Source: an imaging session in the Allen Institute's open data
# Motor cortex cells silenced by a task return one at a time

While a mouse sat with nothing to do, four excitatory neurons in its motor cortex were almost continuously active. When it began working for water, all four fell quiet. Over the next ten minutes they came back, one after another. By the time the third had returned, the mouse had nearly stopped succeeding. Then three of the cells shut off together, success resumed, and the same climb began again.

The mouse's job was to move a water spout using the activity of a single neuron. The task is designed to study learning, but this session produced no lasting improvement. It shows instead that cells of one broad class, in one patch of cortex, run on different clocks. Some wax and wane over minutes, probably with the animal's state, while others mark the events of each trial to a fraction of a second, largely regardless of those slow changes.

## The circuit and the task

The cells lay about 125 micrometres deep in primary motor cortex, in the upper part of layer 2/3. Pyramidal neurons in this layer combine sensory, thalamic and frontal input, excite one another, and drive the deeper neurons that carry commands out of the cortex. In this six-month-old male mouse, excitatory neurons made the calcium indicator GCaMP6s, which brightens when a cell fires and fades over a second or more. Activity is given here as the percentage rise above each cell's quiet level, so 100% means a doubling. The experimenter picked 24 cells, which were imaged about 19 times a second through five minutes of rest and 19 minutes of the task.

One cell, the conditioned neuron, controlled the spout. Each trial began with the spout withdrawn and a sound cue. Whenever the neuron's fluorescence exceeded a threshold, the spout stepped towards the mouth, faster for brighter signals. If it made nine steps, about 6 millimetres, within ten seconds, a lick released water. The next trial waited until the neuron was quiet. The experimenter set the threshold during the rest period and adjusted it four times during the task.

In other work with this task, mice raised the conditioned neuron's activity within tens of trials while most surrounding cells changed little (Daie and colleagues, bioRxiv, 2026). This mouse earned 61 rewards in 82 trials. It succeeded on 32 of the first 38, then on only 2 of the next 10, a stretch of two and a half minutes that I call the lapse. Afterwards it succeeded on 27 of 34. Its earlier training is not documented in these records, although from the first trial it licked promptly when the spout arrived.

## Four rest cells return in order

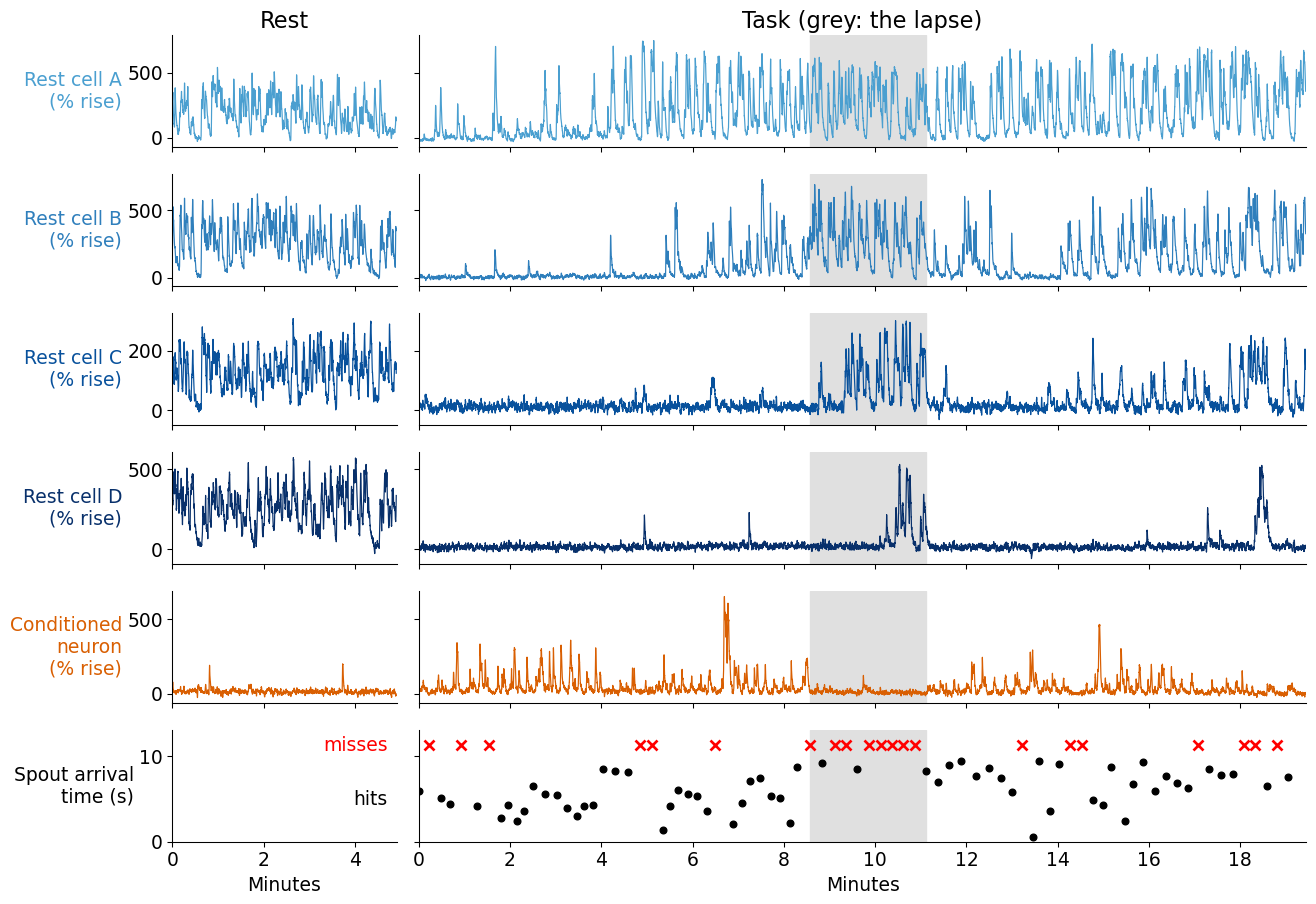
The four rest cells, A to D, were at more than twice their quiet brightness for 66 to 89% of the rest period. In the first four minutes of the task, A reached that level 14% of the time and the other three about 1% or less. They were already quiet in the opening seconds, before any water had been delivered, so drinking was not needed to silence them.

Cell A was firing regularly again by about 4 minutes. B joined at 5.5 minutes, C at 9.4 and D at 10.4. At 11 minutes, within a single trial, B, C and D all dropped to about a third of their resting activity or less, and the mouse began a run of eight rewards. A stayed on. B flickered, then built up again from 14 minutes, and C and then D followed at around 18 minutes, during two more misses.

The cells behaved like rungs on a ladder. Counting a cell as on when it exceeded half its resting activity over a trial, a later cell was on only if all the earlier ones were also on in 81 of 82 trials. Cells with the same amounts of activity but unrelated timing would obey that rule in about 66 trials. Most of this order lay in changes over minutes rather than from trial to trial. A fifth cell, less active at rest, also fell quiet and returned, but it kept its own schedule and was most active after the lapse.

The simplest mechanism is one slowly changing influence acting on four cells with different thresholds. It could be arousal, carried by acetylcholine or noradrenaline and acting through local inhibition. As inhibition weakened, the least restrained cell would escape first. That is a guess, and a gradual relaxation of posture could produce the same order. A faster restraint also seems to operate within each trial. Once cell A had returned, it averaged about 250% shortly after the cue, sank to 75% as the spout arrived, and rebounded to 380% five to six seconds after the reward.

## The upper rungs accompany failure

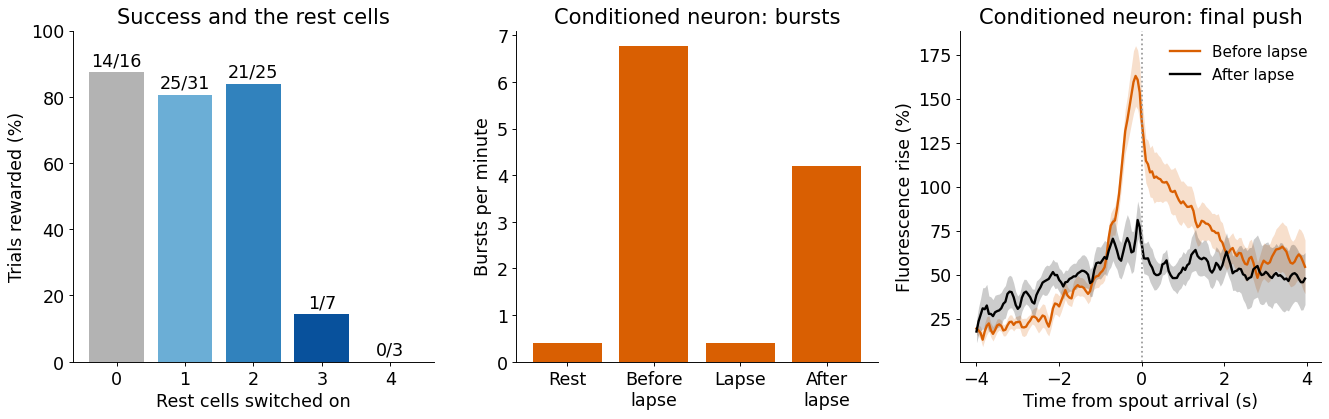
With up to two rest cells on, the mouse succeeded on 60 of 72 trials. With three or four on, it succeeded on 1 of 10. No other alignment of the two records in time gave so poor a success rate (p = 0.012), although the contrast weakened when a much lower level of activity counted as on. Successes were also slower with two rest cells on than with none, but that trend largely vanished once elapsed time was allowed for.

Mice in other tasks move between engaged and disengaged states that last minutes and are related to pupil size and movement (Hulsey and colleagues, Cell Reports, 2024). The rest cells may be a local sign of such a change.

Three observations limit that reading. First, the cells gave only weak warning. Their combined activity just before the cue ranked a miss above a hit 57% of the time, where guessing gives 50%, and C and D alone reached 63 to 70%. Second, the lapse began three trials before C came on, and 12 of the 21 misses occurred with no more than two rest cells on. The upper rungs may therefore be partly a consequence of going unrewarded. Third, the lapse was not simply rest again. Two other cells that were nearly silent at rest averaged 70 and 65% during it, about three times their level on rewarded trials, when drinking quietened them.

## The conditioned neuron switched on, then faded

The conditioned neuron behaved roughly as the opposite of the rest cells. It produced bursts that at least doubled its brightness 0.4 times a minute at rest, 6.8 times a minute before the lapse, 0.4 during it and 4.2 afterwards. The increase mattered, given a threshold set to suit the resting cell. Replayed through a model of the spout's controller, its resting signal typically carried the spout about half way and would have earned water on only 7 to 14% of trials, against the 74% achieved.

There was a hint of early learning. Four of the first seven trials succeeded, followed by 14 in a row, and the neuron's average activity during trials rose from 27% in those first seven to 50% in the next eleven. The gain did not last. Before the lapse, the spout typically finished its journey on one sharp burst, and the neuron averaged 107% over the final second. Afterwards it averaged 66%, and the spout crept in. Median arrival time lengthened from 4.9 to 7.6 seconds, or from 5.1 to 7.2 seconds in a replay with a fixed threshold.

Weaker bursts were only part of the cause. The neuron's brightness between bursts also fell by about 10%, back to its resting value, and restoring that loss in the replay removed about half of the slowing. The recovery from the lapse had outside help, too. The experimenter lowered the threshold shortly before it ended, and the old setting would have given about 20 rewards in the last 34 trials instead of 27.

The bursts were not clearly aimed at the moments when they counted. Of 94 bursts, 53% fell while the spout was under the neuron's control, which was 51% of the time. Replayed trials starting at the real cues succeeded 77% of the time, against 71% when the starts were displaced, a difference within chance. This comparison is somewhat unfair to the mouse, because real trials waited for the neuron to fall quiet.

The mouse may have earned its water mainly by being in a state in which this neuron fired often. Even so, the individual bursts were not part of a general surge. The other 23 cells together predicted only 4% of the neuron's variance in stretches of the recording set aside for testing, or about 13% with the largest bursts given less weight. A shared state probably sets how readily the cell fires, while inputs not sampled here decide when.

## Cue cells kept responding through the lapse

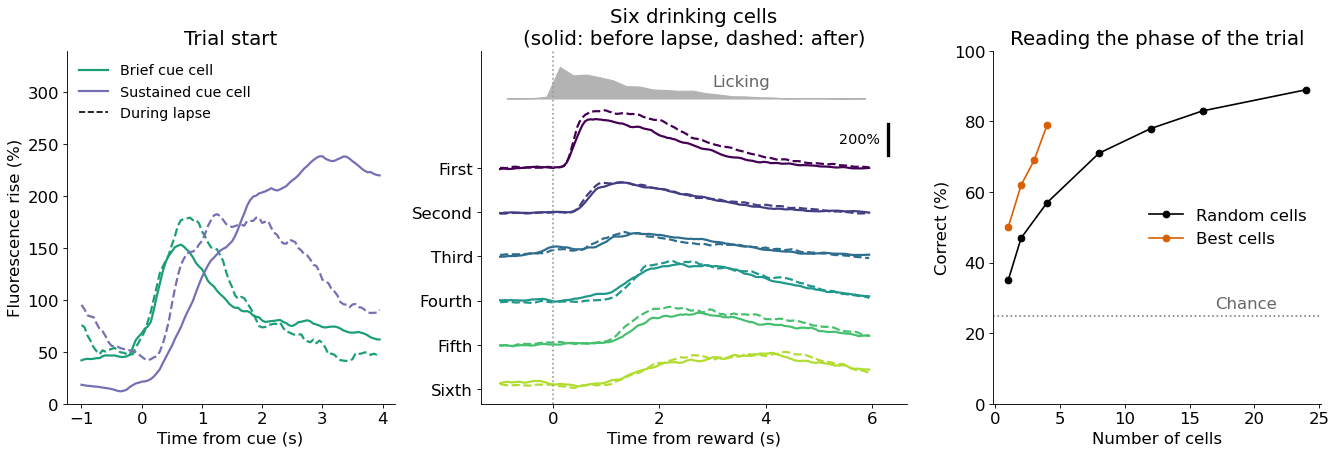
Four cells became more active after the start of a trial, and two were especially clear. A brief cue cell reached half its peak in 0.3 seconds and peaked at 0.7 seconds. A sustained cue cell reached half its peak at 1 second, stayed high while the spout travelled, and began to fall just before it arrived. They rose on 73 and 76 of 81 trials.

The brief response survived the lapse intact, rising by 94 percentage points during it and 77 at other times. The sustained cell also rose promptly, but on most lapse trials did not hold its activity. Three to four seconds after the cue it stood at 98% in the lapse, compared with 231% on other trials, a difference that rests on one run of ten trials.

News of a new trial therefore still reached motor cortex while the mouse was failing. What weakened was the prolonged activity that usually followed. The mouse also licked within 0.13 seconds on both occasions when the spout did arrive during the lapse, which argues against sleep or a loss of interest in water. The brief response probably reflects the sound, the spout's withdrawal, or a quick movement in reply. The sustained one may depend on recurrent or thalamic excitation that needs an engaged animal. It did not need much feedback from the advancing spout: outside the lapse, it reached about 250% on the 38 trials in which the spout had made no more than two steps by then.

## Drinking sets off a stable sequence

Activity changed around the reward in 16 of the 24 cells, rising in eight and falling in eight, though several of the falls began before the water. Six of the excited cells had large responses, with average peaks of 140 to 340%. Five of these were close to silent at rest, and none of the six responded when a trial ended without water or drinking.

They did not start together. The mouse made about 15 licks per reward, at roughly 7.5 per second, and the six cells reached half their peaks at 0.4, 0.65, 0.9, 1.45, 1.45 and 1.8 seconds after the water. The order held on single trials. When both members of a pair responded, the first cell preceded the second on 50 of 54 rewards, and the second preceded the fourth on 56 of 57. The first cell was strikingly punctual, with the middle half of its response times lying between 0.4 and 0.5 seconds.

These responses came too late to have launched the licking. They more probably follow stages of drinking, such as water in the mouth, swallowing and the winding down of the bout. The second cell and the last two tended to start later when the first run of licks lasted longer (correlations of about 0.4), whereas the first cell did not, but this link depended on how long a pause counted as ending a run. A simple chain, with each cell triggering the next, fits poorly, because a late start in the second cell did not delay the fourth (correlation 0.02).

The sequence did not fade as the conditioned neuron did. After the lapse, the six responses were 98 to 125% of their earlier size. In a simple cue-and-water task, reward responses of motor cortical pyramidal cells habituated over a week of learning (Lee and colleagues, eLife, 2022). No such decline appeared here over 61 rewards, though this is a much shorter test.

## Two cells fire when the water is almost in reach

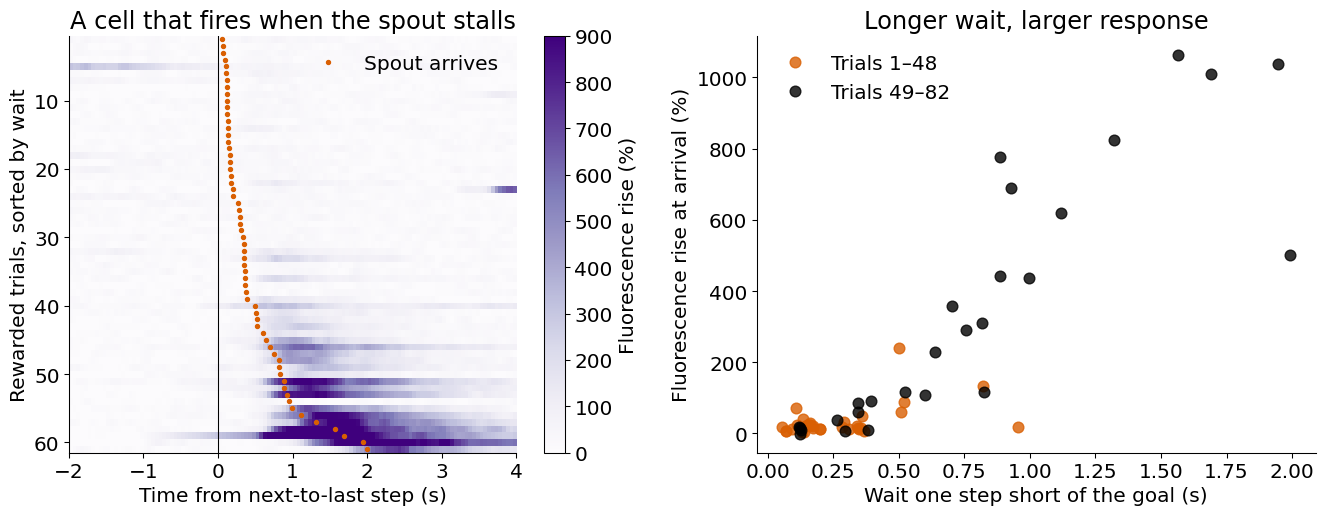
One cell looked like a product of learning. Its activity at the moment the spout arrived grew tenfold, from 35% before the lapse to 343% afterwards, just as the conditioned neuron weakened.

Much of the explanation lies in the spout. Early on, strong bursts swept it through the last position before the goal in a median of 0.17 seconds. After the lapse it lingered there for 0.70 seconds. The cell fired during such waits, reaching half its peak about 0.7 seconds into them. It averaged 29% on the 40 rewarded trials with waits under half a second and 440% on the 21 with longer waits. Its response followed the length of the wait with a rank correlation of 0.76. A second cell did the same, with a correlation of 0.80 and a smaller, earlier response, though it also fired several seconds after rewards.

The misses provide a separate test. On two of them the spout stopped exactly one step short, and as time ran out the first cell peaked at about 1,130% and 200%. Around the end of the other 19 it never rose above about 90%. The larger response came on the fifth trial of the session, so the full response was available from the beginning. Some added change remains possible, since long waits evoked less activity in the first 48 trials than later, but only four early rewarded trials had such waits.

These cells probably accompany attempts to reach a spout that is near but not yet giving water. On five of the long waits, the tongue touched it more than 0.2 seconds before it officially arrived. Licks that met only air were not registered, and in the published task a pole on the spout also meets the whiskers, so reaching cannot be separated from touch or expectation. The broader point is that in a closed loop, weakening one neuron changes what the animal experiences, and that can make another neuron appear to learn.

## A few cells tell the phase of the trial

Because the cells divide the trial among them, a handful can say whether the mouse is waiting for the cue, has just heard it, is about to get the spout, or is drinking. On parts of the session set aside for testing, all 24 cells identified the phase 89% of the time. Guessing gives 25%, and mismatched records gave about 32%. One randomly chosen cell gave 35%, four gave 57% and eight gave 71%.

Four well-chosen cells, usually including cue and drinking cells, reached 79%. The likely reason is that the cue and the water impose strong, repeatable inputs on different cells. The conditioned neuron alone gave 39%, so the cell on which every reward depended told slightly more than a typical cell, and less than the best.

## How far this goes

This is one session in one mouse, with hand-picked cells, so the proportions are not a census of layer 2/3. The ladder rests on four cells and two climbs, and both it and the lapse were defined after the fact. The cells' positions were unavailable, as were measures of pupil and limb movement. Arousal is therefore an interpretation, and any of these signals could be tied to unobserved movement.

The signals also include some light from surrounding tissue, and the brain itself shifted. Small displacements followed the trial cycle, enough by themselves to identify the phase 54% of the time, though allowing for them barely reduced the cells' accuracy. They shared about 40% of the variance of rest cell B. Brightness in some cells jumped at the start of a trial, with cell A losing about a quarter. The main responses were much larger, and differed in timing from cell to cell.

The image also moved by about 6 micrometres near the time cell A returned, and began moving back just as B, C and D shut off, which would fit a change of posture. A simple optical artefact is unlikely, since A stayed active when it moved back and the second climb took place at the original position. General bleaching does not explain the conditioned neuron's dimming, because the typical cell dimmed by only 2%, but a local change of focus cannot be told from a loss of low-level firing. Finally, the rig logged a light-stimulation period of about 2.4 seconds between trials. Whether any light reached the brain is unknown, so an influence on the slow changes cannot be excluded.

The account that best fits is that this patch of cortex kept a dependable record of cues, near misses and drinking, while a slower change of state influenced both the rest cells and the neuron that earned the water. Recording pupil and posture alongside these cells would help show what that state is.

